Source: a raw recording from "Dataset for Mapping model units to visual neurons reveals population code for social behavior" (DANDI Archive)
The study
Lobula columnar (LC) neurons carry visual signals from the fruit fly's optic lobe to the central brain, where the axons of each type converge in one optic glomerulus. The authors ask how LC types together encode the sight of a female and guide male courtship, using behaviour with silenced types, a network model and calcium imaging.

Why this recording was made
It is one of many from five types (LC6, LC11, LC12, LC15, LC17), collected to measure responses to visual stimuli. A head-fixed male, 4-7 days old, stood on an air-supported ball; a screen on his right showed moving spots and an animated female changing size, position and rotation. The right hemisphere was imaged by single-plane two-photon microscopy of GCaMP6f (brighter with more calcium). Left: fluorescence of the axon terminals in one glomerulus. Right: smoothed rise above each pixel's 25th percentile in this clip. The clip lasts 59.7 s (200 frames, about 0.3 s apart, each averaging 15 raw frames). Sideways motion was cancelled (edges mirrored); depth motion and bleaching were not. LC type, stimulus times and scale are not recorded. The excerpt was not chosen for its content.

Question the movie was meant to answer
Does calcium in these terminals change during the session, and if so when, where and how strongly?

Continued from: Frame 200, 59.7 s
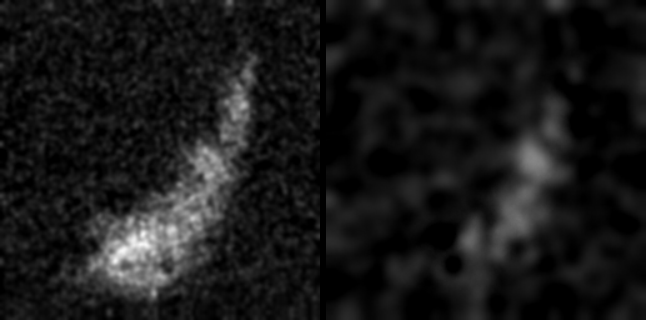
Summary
LC neurons sample the visual scene in the lobula and send axons to one optic glomerulus, where calcium entry into the terminals drives transmitter release. GCaMP6f reports that calcium summed over many terminals.

Four abrupt dimmings (about 11–12, 14–15, 23–24.5 and 29.5–31 s) were the brain moving, most likely out of the imaging plane. The middle and neck faded while displaced arbor appeared at the broad end's margin (14.7 s), and then outline and brightness returned together (25.2 s). The motion correction also had to undo sideways jumps of 7 to 10 percent of the arbor's length, toward the neck. A milder jump came at 18.6 s. The fly probably moved.

Weak bands joined the neck, middle and inner broad end at 3.6–8.4, 21.9–22.5, 26.4–29.1, 35.7–38.7, 45.6–49.8 and 55.5–59.7 s. In most, the brain was displaced one to three percent the other way while the outer broad end dimmed, so movement probably explains much of them. The surround lifted near 1 s, dropped near 51 s and rose again by 52.8 s, probably because of stray screen light.

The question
The movie answers this partly. One event is probably calcium: from 37.2 to 38.1 s, bead-like patches in the broad end and adjoining middle brightened. The most responsive tenth of the arbor rose by about 40 percent and the rest by about 10, then faded by 39.3 s. The brain's position and a small unlabelled gap held still meanwhile. Clear responses in another recording of this dataset have the same beaded look. Weaker candidates are brief rises at 13.2–13.5 and 21.9 s, and one at 50.7 s as the screen's light fell.

The longer bands are poor evidence, because the middle's brightness followed brain position from one moment to the next, without the lag expected of calcium. The bright patches at 14.7 s should not be counted. At its peak the whole arbor rose only about 20 percent, against 65 to 75 percent in three other recordings. Without the stimulus record or LC type, visual drive cannot be shown.

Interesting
1. From about 28 s, the bands recur roughly every ten seconds, and so do the small displacements of the brain. A slow rhythm in muscle tone or body fluid could move the brain, or repeated stimuli could make the fly move. Confidence is moderate for the link to position and low for the rhythm, with so few cycles. Stimulus logs, and volumetric imaging with a calcium-insensitive red marker, would separate these.

2. All four large displacements fall in the first 31 s, and at least the last two show a fast exit and slower return. The male may have changed behavioural state, or the muscles pulling on the brain may have become quieter. I am confident of the clustering and unsure of its cause. Synchronized video of legs, proboscis and abdomen would test it.

3. A small unlabelled gap keeps its place in the broad end (13.2, 36.9, 37.8, 58.2 s) and is lost in large displacements. Its apparent fading at other times is within photon noise. It could be a trachea, glia or a large neurite of another cell. I am fairly confident it is structural. A depth stack with tracheal, glial and neuropil markers would identify it.

